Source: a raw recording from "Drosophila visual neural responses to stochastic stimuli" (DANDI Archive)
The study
The authors image neurons of the motion-detection circuit in the optic lobe of living fruit flies during visual stimulation. They alter ion channel expression in single cell types to ask how the timing of excitatory and inhibitory inputs to the direction-selective T4 (light-edge) and T5 (dark-edge) cells relates to speed tuning.

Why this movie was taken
It is one recording of many, not chosen for what it shows. The fly is a female, by its label (T4T5_GC6f_Tm3) a genetic control with the Tm3 driver and no manipulation; Tm3 excites T4. T4 and T5 express GCaMP6f, which brightens as calcium rises (two-photon, 930 nm). Left: fluorescence, fixed contrast. Right: dF/F against each pixel's 25th percentile in this clip, -41.3% (black) to +605.7% (white), dim pixels damped. The clip covers 0 to 59.69 s in 195 frames, the first 780 of 12762 raw frames, 4 averaged per frame; times assume 13 Hz (the series header says 3 Hz, taken as an error). Frames seem already motion-corrected, so black margins and jumps can occur; bleaching is uncorrected. Stripes or uniform flicker are probably stray stimulus light. The stimulus shown and the scale are not recorded; the view may be rotated or mirrored.

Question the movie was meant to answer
In this control fly, does T4/T5 calcium change during the session's opening minute, and if so where and when?

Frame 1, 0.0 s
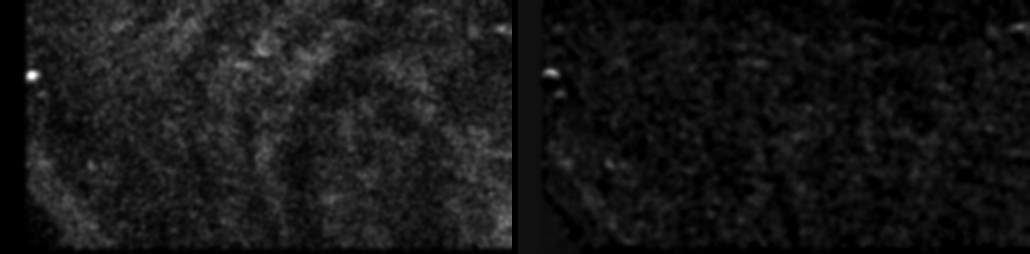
T4 and T5 neurons compute the direction of local motion in the fly's optic lobe. From other work, T4 dendrites lie in the innermost medulla layer and T5 dendrites in the first lobula layer, and both send axons to the four lobula plate layers, one per preferred direction (PMC5582866, PMC6338461). T4 receives fast cholinergic excitation from Mi1 and Tm3, flanked by slower or offset inhibitory inputs such as Mi4, C3, CT1 and Mi9. An edge moving the preferred way makes these signals combine into a large depolarization, which opens voltage-gated calcium channels. The study asks how the timing of these inputs sets the speed to which T4 and T5 respond best. This fly carries the Tm3 driver but no channel manipulation, so its Tm3 cells should be normal.

Here the T4/T5 processes sit near their low-calcium baseline: GCaMP6f gives only faint, diffuse bands of neuropil, and dF/F is close to zero nearly everywhere, including the central close-up. The bands could be axon layers or dendritic neuropil, but I cannot assign them. The one compact spot at the left edge is bright, but its dF/F is only a rim on one side, as a bright object slightly out of place would give, so it is no evidence of an active process. Nothing yet suggests a coordinated motion response.

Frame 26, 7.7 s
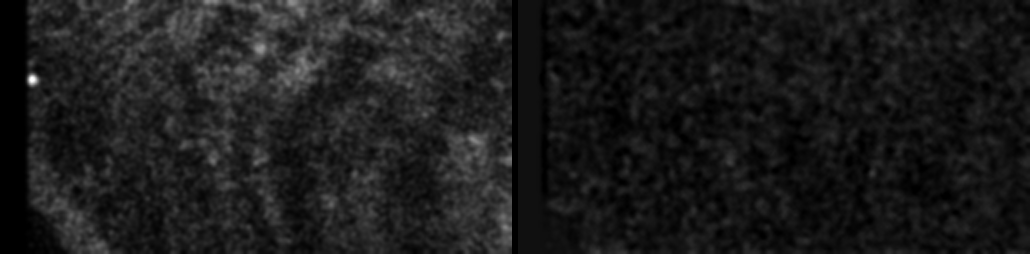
T4 and T5 stay near their low-calcium baseline through most of these first eight seconds. The curved neuropil bands keep their layout, and apart from a slight, scattered brightening in the first second, dF/F stays near zero across the tissue until about 7.4 s, when a few upper processes brighten faintly. No layer brightens as a unit, as one might if edges were moving in its preferred direction.

This quiet fits what is known from other work: T4 and T5 respond weakly to static or uniform scenes, because without motion their excitation and inhibition do not combine into a large depolarization. Stray light reaching the detector is low and steady from about 2 to 7 s, even beside the labelled tissue, so the fly probably faces a dim, unchanging scene. The stimulus is unrecorded, and GCaMP6f could still miss weak or subthreshold input.

The spot at the left edge stays equally bright throughout while its dF/F rim comes and goes, as expected from a steadily bright object shifting slightly.

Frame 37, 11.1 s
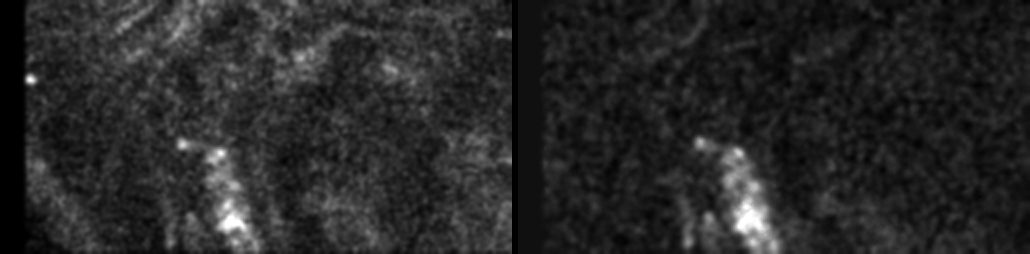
T4/T5 neurons now leave baseline, with calcium rising in separate groups of processes rather than throughout the tissue. From about 8.3 s, thin parallel processes along the upper neuropil brighten, joined by a nearby patch. By 10.5 s the strongest signal has passed to a neighbouring process, and it is weaker by 11.1 s. A second site, first a small spot at the lower edge, strengthens by 10.5 s and within 0.6 s becomes a beaded strip running up one curved band, with dF/F far above anything earlier. The surrounding tissue keeps its layout, so displacement is an unlikely cause. A faint haze also grows from about 7.5 s, by the same amount in and outside the labelled tissue. It is therefore stray stimulus light rather than calcium, and the fly's scene is probably growing brighter.

The strip is probably a set of T4/T5 axon terminals in one lobula plate layer, its beads resembling synaptic swellings, though a dendritic layer is possible. Neighbouring columns activated in turn by a moving edge would explain both the handover and the confinement to one band. A gradual brightening suggests a light edge, which from other work drives T4 rather than T5 (PMC5582866), but this remains a guess.

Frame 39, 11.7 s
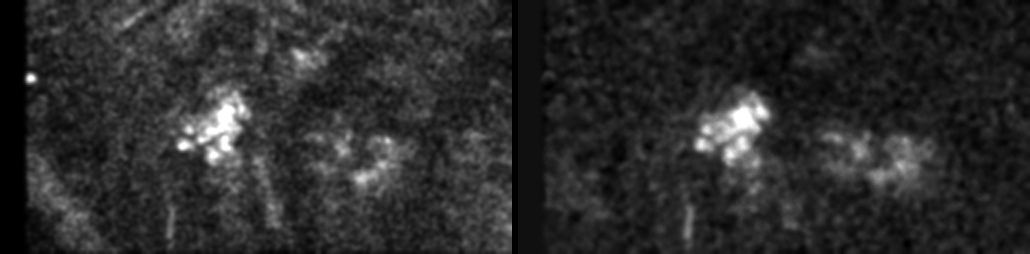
Calcium activity now travels along the band of T4/T5 processes instead of lighting it all at once. At 11.1 s the lower end is strongest. By 11.4 s it has dimmed while compact swellings higher up brighten, and by 11.7 s the peak sits in a beaded cluster at the upper end. The steady left-edge spot and the thin process nearby hold position, so this is probably a handover between neighbouring processes rather than tissue movement. The fall within about 0.3 s suggests calcium influx there was brief, with GCaMP6f following it down quickly.

In other work, neighbouring T4/T5 cells view neighbouring points in space, so a passing edge would activate them in sequence; that remains my leading guess here.

A second neuropil patch across the dark gap, faint at 11.4 s, is clearly active by 11.7 s. Activity is therefore no longer confined to one band, which weakens the single-layer reading: this patch could be another lobula plate layer or a dendritic region.

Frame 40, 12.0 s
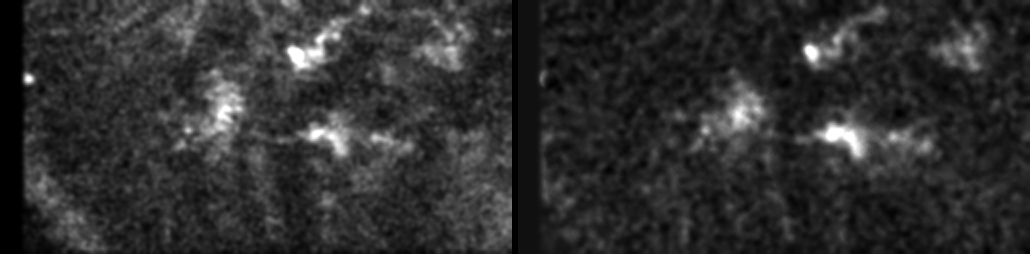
T4/T5 activity is now spread over at least four sites, as the first band quiets and others take over. Between 11.7 and 12.0 s its compact bright swellings fade to a diffuse, weaker glow, probably because calcium influx has largely stopped there and pumps and buffers are clearing the rest. Across the dark gap, the second patch's peak shifts to its near side, where a branched process lights up strongly and sends a thin extension toward the first band. Above it, a spot that was only faint becomes a bright knob trailing a beaded neurite, probably an axon with synaptic swellings, and a fainter patch appears farther along the same side.

The left-edge spot barely moves, so displacement cannot explain these large dF/F rises. Near-simultaneous activity at separate sites weakens my single-edge guess: several moving features, or one edge seen by cells whose processes lie in different regions, would fit as well.

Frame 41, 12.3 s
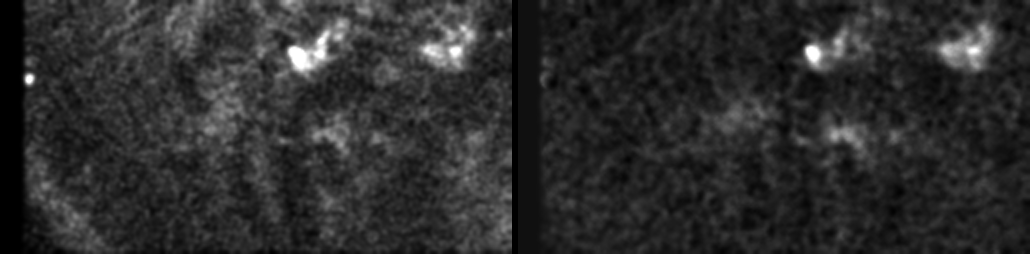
T4/T5 activity has shifted again: the two sites that led at 12.0 s are shutting down while the two farther up carry on or strengthen. The branched process across the gap loses most of its dF/F within about 0.3 s, and the first band sinks to a faint haze. Calcium influx has probably ended in both, leaving clearance and GCaMP6f's own decay to set the fall. The knob stays near its peak, although the far end of its beaded neurite dims, so calcium is not uniform along that process. The more distant patch, faint before, becomes a strongly active cluster of swellings.

This staggered rise and fall suggests that each group is driven only briefly, which partly restores the moving-edge idea I weakened in the last note: the overlap at 12.0 s may have been a handover. Groups tuned to different directions or to light versus dark edges could also respond in turn, and without the stimulus record I cannot separate these.

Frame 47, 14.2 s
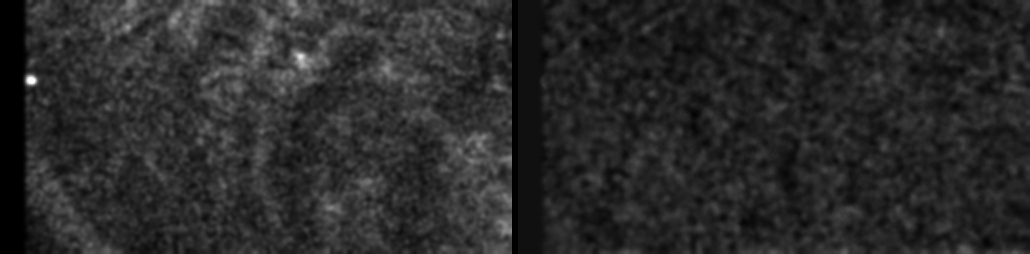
The T4/T5 response ends here, with every active group falling back and no new group taking over. The first band and the branched process lose nearly all their remaining signal by 12.6–12.9 s. The distant cluster fades next, to about a quarter of its peak by 12.9 s and close to noise by 13.5 s. The knob declines more gradually, halving in about 0.9 s, with its neurite fading sooner.

Calcium influx has probably stopped everywhere, leaving pumps, buffers and GCaMP6f's decay to set the tails. The knob's longer tail could reflect a larger calcium load, slower clearance, or weak input that outlasted the rest. At 14.2 s it still stands above its surroundings by about a sixth of its peak, so a last remnant of the response is probably still clearing there.

This recovery makes each activation a transient and argues against sustained drive. A faint haze remains over the whole field, equally outside the labelled tissue, so it is stray light rather than lasting calcium. It stopped climbing at about 12–13 s, when the response began to fail, as expected if a light edge had finished crossing the fly's view.

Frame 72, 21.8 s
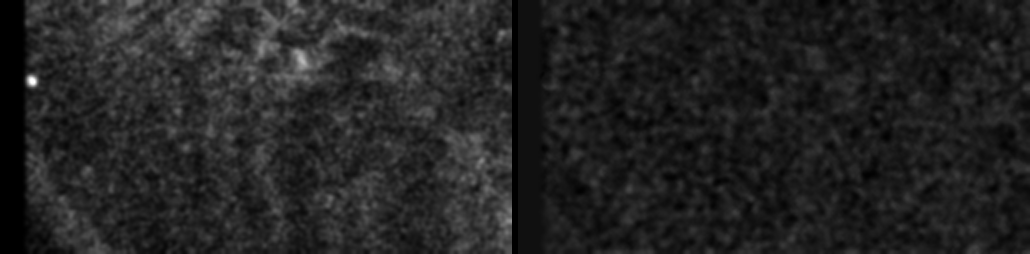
T4 and T5 stay at low calcium for these seven to eight seconds. Once the knob's last trace has cleared, by about 15 s, no frame shows renewed local activity in the first band, the branched process or the distant cluster. The whole field stays 30–45% above its own reference level, but evenly, and just as much beside the labelled tissue, so this plateau is stray light and not a sustained T4/T5 signal. The knob's soft glow varies slightly without a clear local rise, probably resting GCaMP6f signal.

The cells have therefore cleared their calcium load without a visible rebound or lasting aftereffect. The steady haze suggests that the screen is now bright but unchanging, and T4/T5 stay quiet under it, as expected of cells that respond to motion and not to brightness itself. Quiet in both the dim scene before the burst and this bright one suggests that these processes have little strong spontaneous activity. Weak or subthreshold input could still be present, since GCaMP6f may miss it.

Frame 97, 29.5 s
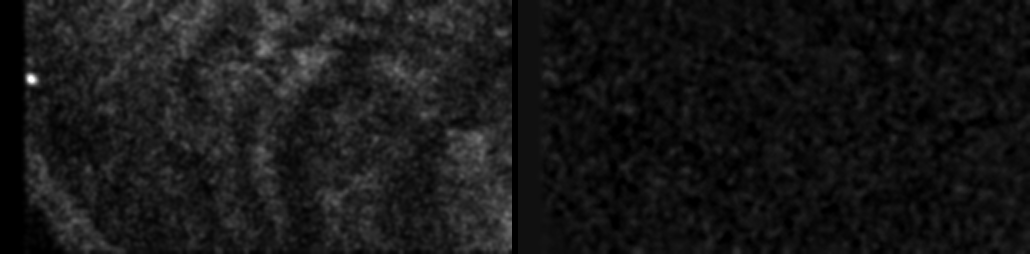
T4 and T5 fire a second, smaller and briefer episode, again as a sequence, then return to baseline. From about 22.2 s a fine oblique process outside the curved band brightens, and at 23.1 s the lower part of the band itself. The strongest activity follows at 23.4–24.0 s: a beaded cluster and then a ring of swellings light up successively higher along the band, with dF/F above 500% at the peak, while a patch across the dark gap joins in. Only weak remnants last from 24.3 s to about 25.8 s, with a faint rise at the distant upper site near 24.6 s. A straight process near the upper margin brightens briefly at 26.2 s, and dF/F is near zero by 27 s.

The run follows the same band and the same direction as at 11.1–11.7 s, so neighbouring T4/T5 terminals are probably again driven in turn by motion of the same heading. This time the stray light is falling, from about 21 to 27 s, so a dark edge is the likelier drive. From other work dark edges excite T5, whose axons share layers with T4 of the same preference (PMC5582866). That would explain the same band being used, and the fine oblique process, hardly active before, may then belong to T5.

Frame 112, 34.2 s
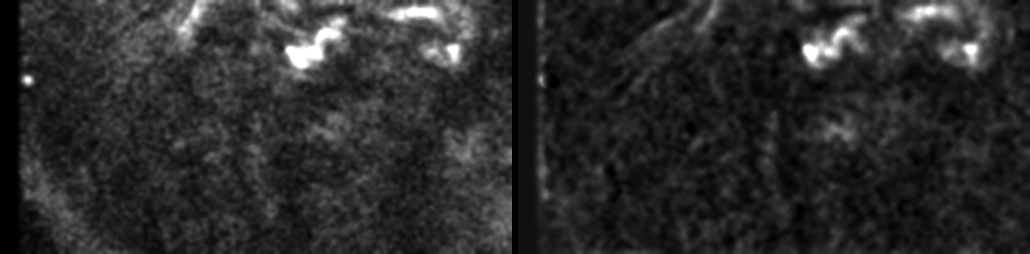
T4/T5 neurons enter a third calcium episode that builds from weak, scattered activity to strong local activation. A small swelling in the upper neuropil brightens at 30.2 s and is quiet by 31.1 s. At 32.0 s a thin, winding process and a nearby swelling show raised dF/F; by 32.6 s the rise involves fine parallel processes and weak, scattered patches. By 33.2 s signal appears at the far upper edge and within 0.3 s becomes a thick arc, which peaks at 33.8 s, curling down into a swollen end. A second thick, winding process nearer the centre follows and leads by 34.2 s.

These two sites match the distant cluster and the knobbed neurite of the first episode. There the knob rose first and the distant cluster peaked after it, both behind the curved band; now the distant site leads and the band is still quiet. This suggests motion crossing the receptive fields in the opposite direction. The stray light has been rising again from about 31.5 s, so a light edge driving T4 is the likeliest cause, though nothing here reports the stimulus directly.

The tissue shifts slightly sideways, so faint dF/F along the left margin may be displacement; the strong, local rises are too large for that.

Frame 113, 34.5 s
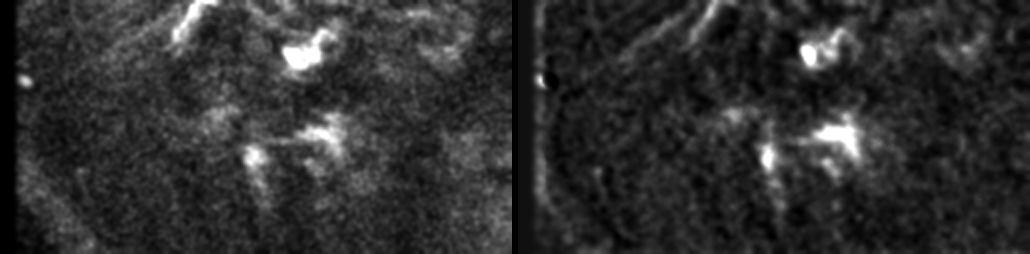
T4/T5 activity spreads from the upper neuropil into its middle, as one upper group shuts down and two new sites switch on. The arc with the swollen end loses most of its dF/F within 0.3 s, so its calcium influx has probably ended. The thick, winding process stays strongly active at its swollen end while its thinner arm dims, and the oblique process near the upper margin rises a little further.

The branched patch below was already faintly raised at 34.2 s and now brightens strongly, sending a thin, beaded extension toward a second site. There, a faint elongated process gains a bright swelling with a tapering tail. The extension may be a neurite, but I cannot tell whether it joins the two sites.

This again resembles brief, staggered drive to separate T4/T5 groups, as a moving feature could give. The order distant cluster, knob, branched patch and then the neighbourhood of the bands is the first episode's sequence in reverse, which supports motion the other way. The elongated process does not lie in the strip that ran at 11 s but in the curved band next to it, which was then only weakly active. The small sideways shift cannot explain such unequal changes.

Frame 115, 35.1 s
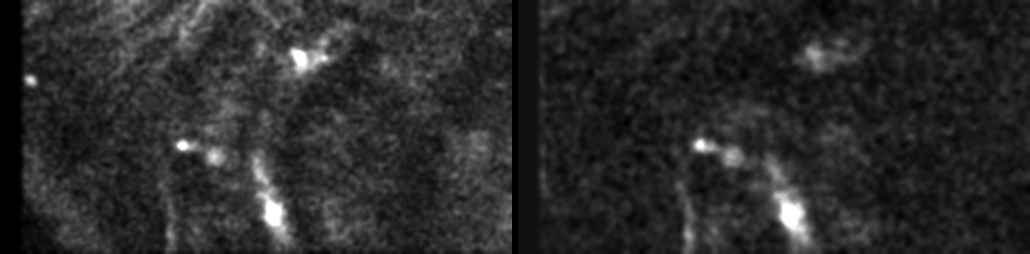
T4/T5 activity now moves down the elongated process toward the lower edge, while the groups that led at 34.5 s shut down. The branched patch loses about half its signal by 34.8 s, narrowing to a ring, and is nearly at baseline by 35.1 s. Meanwhile the elongated process brightens along its length, then its upper swelling fades as a lower one becomes the strongest site. The tissue's slight sideways drift cannot produce this.

Voltage spreads through one small neuron in milliseconds, so a handover lasting about 0.6 s suggests several overlapping T4/T5 processes driven in turn, as a moving edge would do. My 34.5 s description of one process with a tapering tail was probably too simple. At 11 s activity ran away from the lower edge in the strip next to this one, so two neighbouring bands carry runs in opposite directions. Adjacent lobula plate layers with opposite preferences, such as 1 and 2 or 3 and 4 (PMC5582866), would give this pattern, though I cannot confirm which layers these are.

To one side, two joined swellings and a thin neurite below them also switch on, perhaps terminals and their axon. They were active in the first episode too, so not every site follows one direction only. The winding upper process is decaying, its calcium influx probably over.

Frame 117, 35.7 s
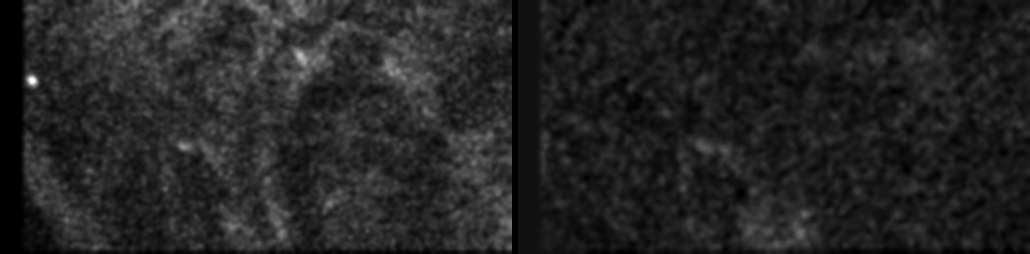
The third T4/T5 episode is ending, with its leading groups falling close to baseline within about 0.6 s. By 35.4 s the elongated process has lost most of the signal in its upper part, and its weaker peak lies nearer the lower edge, so the run continues downward as it fades. The winding upper process has dropped to about a third of its peak. The two joined swellings still hold strong dF/F while their thin neurite fades. By 35.7 s only a trace remains there, plus a weak, diffuse patch at the lower edge that could be residual calcium or low-level new activity.

Calcium influx has probably stopped, leaving clearance and GCaMP6f's decay, as when a moving feature leaves the receptive fields or motion stops. The quiet tissue around these sites keeps the same structure through the fall, so movement in depth is unlikely to be the main cause. With the activity leaving by the lower edge, where the first run had entered, a feature crossing the opposite way remains the best explanation.

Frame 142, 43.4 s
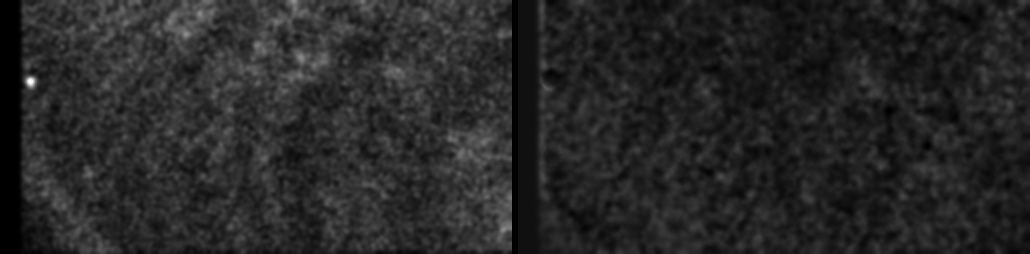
T4 and T5 clear the last calcium of their third episode and stay quiet for the next six to seven seconds. The trace on the two swellings and the weak patch at the lower edge are gone by about 36.9 s, with only a hint of the thin neurite until 37.2 s. That patch was therefore residual calcium or a brief response, not the start of another sequence. No local rise, rebound or sustained plateau follows. The even haze, 30–40% above reference, is present outside the labelled tissue too and is stray light, as in the quiet period after the first episode.

Quiet has now followed all three episodes, which supports discrete drive over continuous firing. The activity peaked near 12, 23.5 and 34.5 s, a regular spacing of about 11 s, with the stray light rising in the first and third episodes and falling in the second. Regular alternation of light and dark edges with static scenes between them would explain this better than spontaneous bursts.

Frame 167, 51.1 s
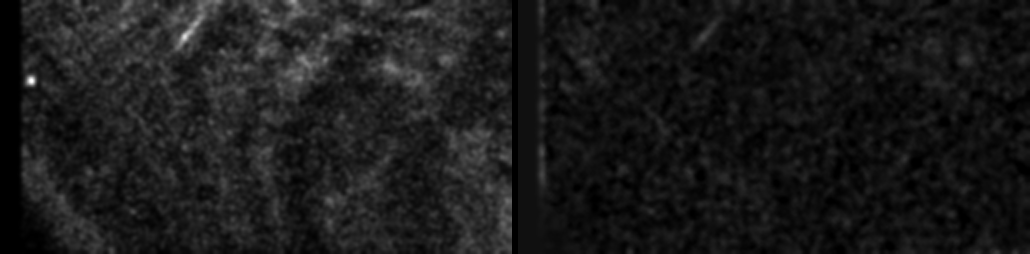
T4 and T5 go through a fourth episode, brief and smaller than the first and third, and it runs in the opposite order to the second. Neuropil in the upper part, at the distant side, rises at 45.8–46.2 s. Activity reaches the patch across the dark gap at 46.5 s, then at 46.8–47.1 s the curved band used at 34.5–35.4 s and a cluster of swellings beside it, with dF/F close to 600% at the peak. The band's signal slides toward the lower edge by 47.4 s, and a fine oblique process outside the bands is the last to light up, at 47.4–48.3 s. A weak trace lasts until about 49.8 s. At 50.2–51.1 s a straight process near the upper margin is slightly raised.

The second episode used many of these sites the other way round: oblique process first, then the neighbouring band upward, then faintly the distant site. Stray light falls in both, so dark edges moving in opposite directions, exciting T5, are the likeliest drive. The oblique process was clearly active only in these two dimming episodes, which fits a T5 fibre. The straight upper process appeared after both dimmings, so its small rise may be a delayed response rather than a focal shift.

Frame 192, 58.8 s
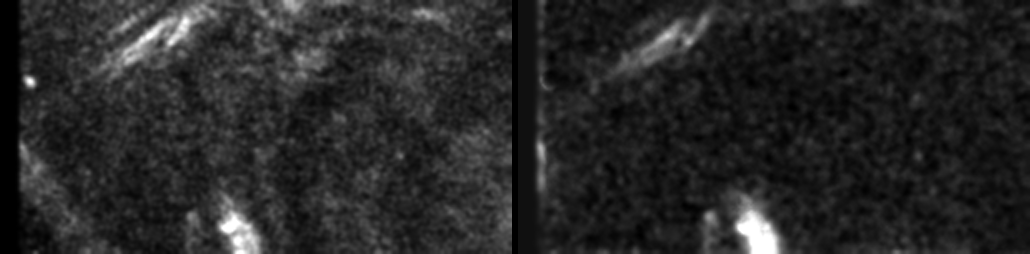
T4/T5 neurons start a fifth calcium episode, which recruits weak, scattered groups before driving two sites strongly. A small upper patch with a thin neurite rises at 52.3 s but is back at baseline by 53.5 s. At 56.3 s a thin, winding process and several patches across the upper neuropil are moderately raised. By 57.5 s these have mostly faded, while oblique processes and a patch at the upper margin are active. At 58.8 s fine parallel processes and a thick strip at the lower edge hold high dF/F, far more than the slight sideways shift could give.

The stray light climbs again from about 56 s, so a light edge driving T4 is again the likeliest cause. The strong phases of the first, third and fifth episodes lie about 24 s apart, all during brightening. This one begins like the first: upper parallel processes followed by a strip at the lower edge, as at 10.5–11.1 s and in the same band, whereas the third began at the far upper side and used the neighbouring band. Brightening edges that alternate in direction would explain both the 24 s spacing and this difference better than rhythmic spontaneous bursts.

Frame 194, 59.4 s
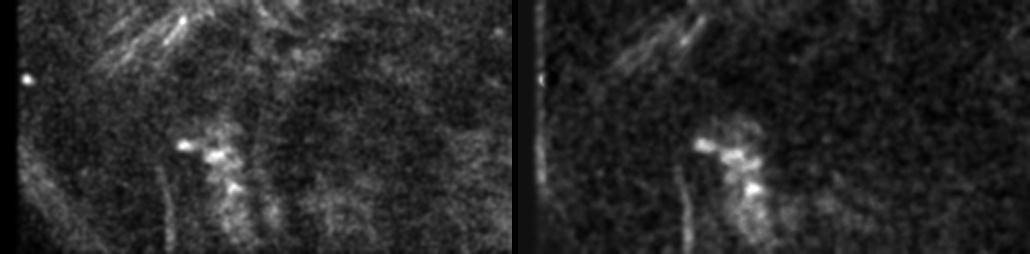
T4/T5 activity again runs up the curved band away from the lower edge, as it did at 11.1–11.7 s. At 59.1 s the lower strip still leads, while a faint haze of raised calcium reaches ahead of it. By 59.4 s the strip has sunk to a weak glow, and separate swellings higher up carry the signal, one of them set off to the side. Calcium influx has probably ended below and begun in neighbouring terminals, as a moving edge would cause. The thin neurite beside the band also switches on, just as it did at 11.4 s, so it probably belongs to the same response. The upper parallel processes fade unevenly, with one segment holding its signal.

The match in place, direction and timing, 48 s apart to within about 0.3 s, favours a repeating visual sequence over spontaneous bursts. Activity around 35 s ran toward the lower edge in the neighbouring band, so the 24 s spacing probably separates opposite motion directions within a 48 s cycle, with dark edges in between. A single repeat cannot prove this.

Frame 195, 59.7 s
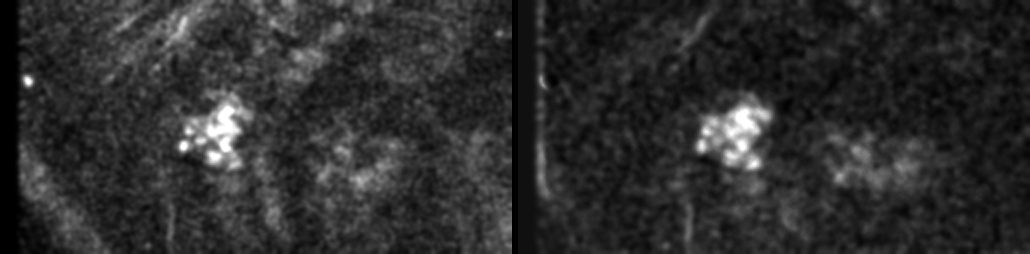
The active front reaches the upper end of the curved band, where a compact cluster of T4/T5 swellings now holds very high dF/F. The lowest strong swelling of 59.4 s has sunk to a faint glow, two above it stay active in nearly the same place, and a new group beyond them switches on. Separate neighbouring terminals are therefore probably being recruited in turn, since tissue displacement would have carried all the swellings together. The upper parallel processes and the thin neurite beside the band are fading, as calcium influx there ends.

Across the dark gap, the second neuropil patch becomes moderately and diffusely active, just as it did when the first run reached this point at 11.7 s. The later steps of the sequence thus also recur after about 48 s, in the same order and timing, which strengthens the case for a repeating visual stimulus. A moving edge remains the likeliest drive, unproven without the stimulus record. The clip ends before showing whether the branched process and knob follow again.

